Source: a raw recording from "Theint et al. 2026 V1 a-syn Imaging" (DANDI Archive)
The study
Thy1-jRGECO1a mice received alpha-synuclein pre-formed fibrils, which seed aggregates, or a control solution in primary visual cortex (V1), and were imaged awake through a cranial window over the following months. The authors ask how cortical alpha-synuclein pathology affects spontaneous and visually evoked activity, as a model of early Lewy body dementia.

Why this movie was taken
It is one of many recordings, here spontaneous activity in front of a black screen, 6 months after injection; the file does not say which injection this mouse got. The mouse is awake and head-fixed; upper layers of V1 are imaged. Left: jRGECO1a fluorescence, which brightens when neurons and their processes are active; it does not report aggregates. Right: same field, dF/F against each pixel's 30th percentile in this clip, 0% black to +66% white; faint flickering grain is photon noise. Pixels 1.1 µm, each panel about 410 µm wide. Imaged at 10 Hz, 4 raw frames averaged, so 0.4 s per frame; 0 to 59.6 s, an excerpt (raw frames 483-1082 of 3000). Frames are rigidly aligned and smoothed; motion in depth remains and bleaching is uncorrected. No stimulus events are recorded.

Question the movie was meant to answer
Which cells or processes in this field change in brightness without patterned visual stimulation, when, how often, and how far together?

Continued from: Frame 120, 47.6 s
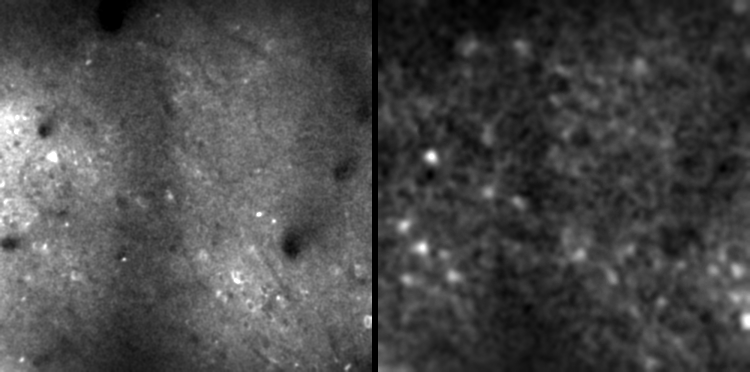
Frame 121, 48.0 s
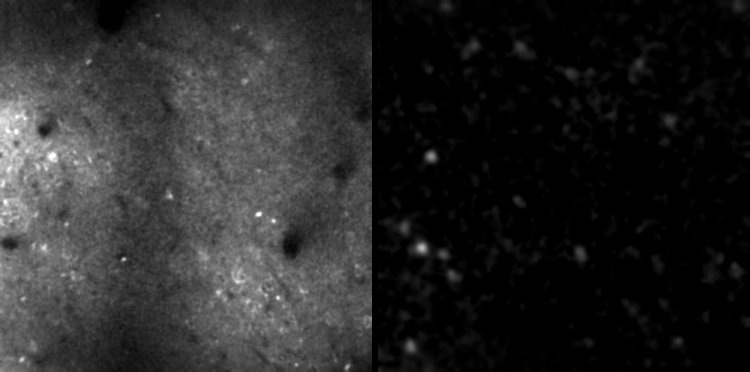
The shared activation ends within 0.4 s: neuropil falls to or below baseline almost everywhere, leaving a few somata to carry the remaining signal. Any common drive to axons and dendrites was therefore brief. So fast a drop is within what the sensor can follow in this line [PMC6181368], and the rings in the cluster below the band look much as they did before the surge, so most of it is probably calcium clearing.

The two leading cells now separate. The filled soma beside the bright neuropil dims but stays raised, and its outline remains in the raw image, which fits calcium clearing after real firing or a few further spikes. The far-edge neuron loses almost all its dF/F signal while its ring stays in view, so its calcium really rose and fell, probably one short burst.

A soma below the bright neuropil is now among the strongest sites, and two cells about 55 µm apart near the upper edge persist faintly. These cells outlast the neuropil, probably reflecting their own firing or slower calcium decay.

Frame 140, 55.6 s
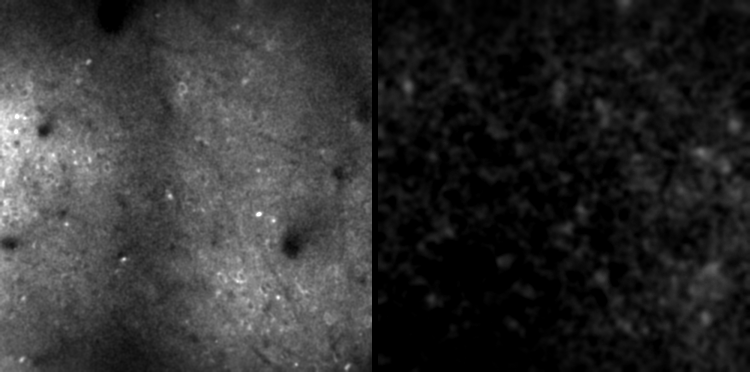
The network keeps alternating between modest shared activity and near-silence, with no strong wave, and by 55.6 s only faint far-side neuropil is raised. Individual neurons carry the stronger signals. The ring-shaped cell at the far edge climbs again from 48.8 s, saturates dF/F at 49.2 s, far above its surroundings, and fades through 50.0 s, probably a burst of spikes. The filled soma beside the bright neuropil nearly clears at 48.4 s, is strong at 49.2 s, silent at 50.0 s and strong again at 50.8-51.2 s, separate bouts.

The ring-shaped neuron in the cluster below the band fires at 50.8-51.6 s, saturating at 51.2 s, and again at 53.6 s, when the cell at the band's near edge about 185 µm away flares with it, as at 38.0 s. A soma across the band is bright at 49.2-49.6 s, gone by 50.4 s, peaks at 51.6 s and is gone by 53.2 s, two bouts. A cell near the large vessel joins it only at 52.0 s.

Almost the whole field drops below baseline at 50.0-50.4 and 54.0-54.4 s. These quiet frames match earlier ones in fine structure, so both are probably real pauses. The ring above the band is crisp at 55.6 s yet only faintly raised: being in focus does not by itself produce a strong signal.

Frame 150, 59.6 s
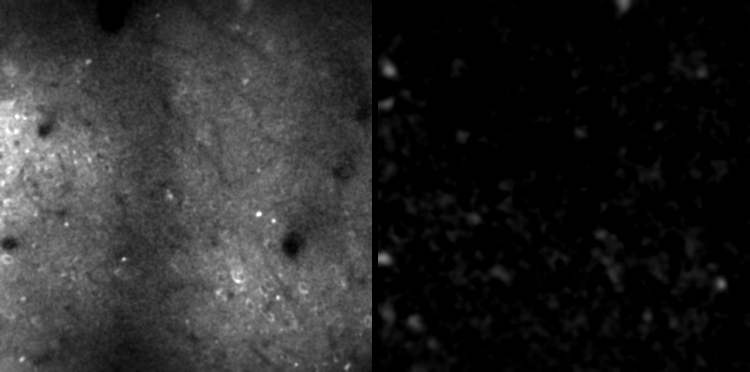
The network ends the clip with local, cell-specific firing and no strong shared wave. The ring above the band and another near-side cell flare at 56.0 s during a slight neuropil rise, and the ring fades over the next 0.8 s. A ring-shaped neuron in the cluster below the dark band is raised at 56.0 and 56.8 s, falls to a weak level through 58.4 s and flares most strongly, near +60%, at 58.8 s. Its ring stays visible throughout, including at 59.6 s when the signal has gone, so it probably fired separate bouts, with only partial clearance of calcium between them.

Other neurons keep different schedules. A cell toward the far edge is strong at 57.6-58.0 s. A soma in the bright neuropil is raised at 58.4 s and brighter at 58.8 s, when a near-side cell about 220 µm from the ring neuron is also strong, so recruitment can be distributed while neuropil rises only modestly.

By 59.6 s that near-side cell has dimmed and neuropil is near or below baseline. The tissue's fine structure changes no more than usual in this last fall, so it probably reflects activity subsiding.

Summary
Excitatory neurons in awake visual cortex kept firing without patterned input. Spikes let calcium into somata, dendrites and axons, and jRGECO1a reported it; because this sensor loses half its signal in 0.1-0.2 s in such mice [PMC6181368], signals lasting a second mean continued firing. Activity took two forms. In shared waves, neuropil and scattered somata brightened together, by 10-25% of the field's baseline: at 3.2, 4.4-5.2, 7.2, 10.8-12.0, 16.0, 18.8, 25.2, 27.2, 30.8, 38.0, 44.0 and 47.6 s, with weaker rises between. Common excitation is likely but unproven. Between waves, small and changing groups of neurons fired on their own schedules. From 37 s a ring-shaped neuron in the cluster below the dark band fired about eight bouts.

The focal plane probably moved during several surges (3.2, 25.2, 38.0, 47.6 s), inflating them and adding cells. The silences share one stable image from 10 to 54 s, so most look like real pauses. Slow dimming of about 6%, mostly in the first half, makes early waves look larger.

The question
The movie answers this partly. Somata, and neuropil as a whole, changed brightness; single processes could not be followed reliably. Rises of any clear size came about every 2 s, the larger waves every 2-9 s, without a firm rhythm. Wave participants lay more than 300 µm apart at 3.2 and 18.8 s, and almost 400 µm at 47.6 s, nearly the field's width, so true extent is unknown. Local groups spanned about 70-120 µm (27.2, 42.4 s). The firmest firing is where a ring stayed visible while its signal came and went (37.2-43.2, 47.6-50.4, 56.0-59.6 s). Another spontaneous recording from this mouse fluctuates almost as much, one from another mouse about a third as much. The movie cannot show any effect of alpha-synuclein, because the injection is unknown for all of them.

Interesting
1. One ring-cluster neuron fired at 37.2, 40.0, 42.0, 45.6, 50.8, 53.6, 56.8 and 58.8 s, 2-5 s apart, after long quiet. This could reflect fluctuating network drive or unusual excitability. I am fairly sure of the bouts, but not of any rhythm. Test: extract traces from the full recording with depth correction, and compare intervals with shuffled data.

2. Some somata peaked after the neuropil (7.6 s against 7.2 s). Leading cells mostly changed from wave to wave, yet one soma beside the bright neuropil joined at 3.2, 4.4, 10.8, 25.2 and 47.6 s. Incoming axonal activity may precede local spiking, with a few reliable followers. Confidence is low to moderate, because focus moved. Test: volumetric imaging at the raw 10 Hz or faster, with axons and somata labelled separately.

3. The strongest waves coincided with changes in the image plane, though steady spots did not brighten with the tissue. The mouse may have been moving, with movement or arousal driving both brain motion and activity, or motion may create part of the apparent synchrony. In darkness, most V1 excitatory cells respond little to running [PMC5030095], so movement alone may not suffice. Test: record running and pupil, with a static second fluorophore to correct for depth.

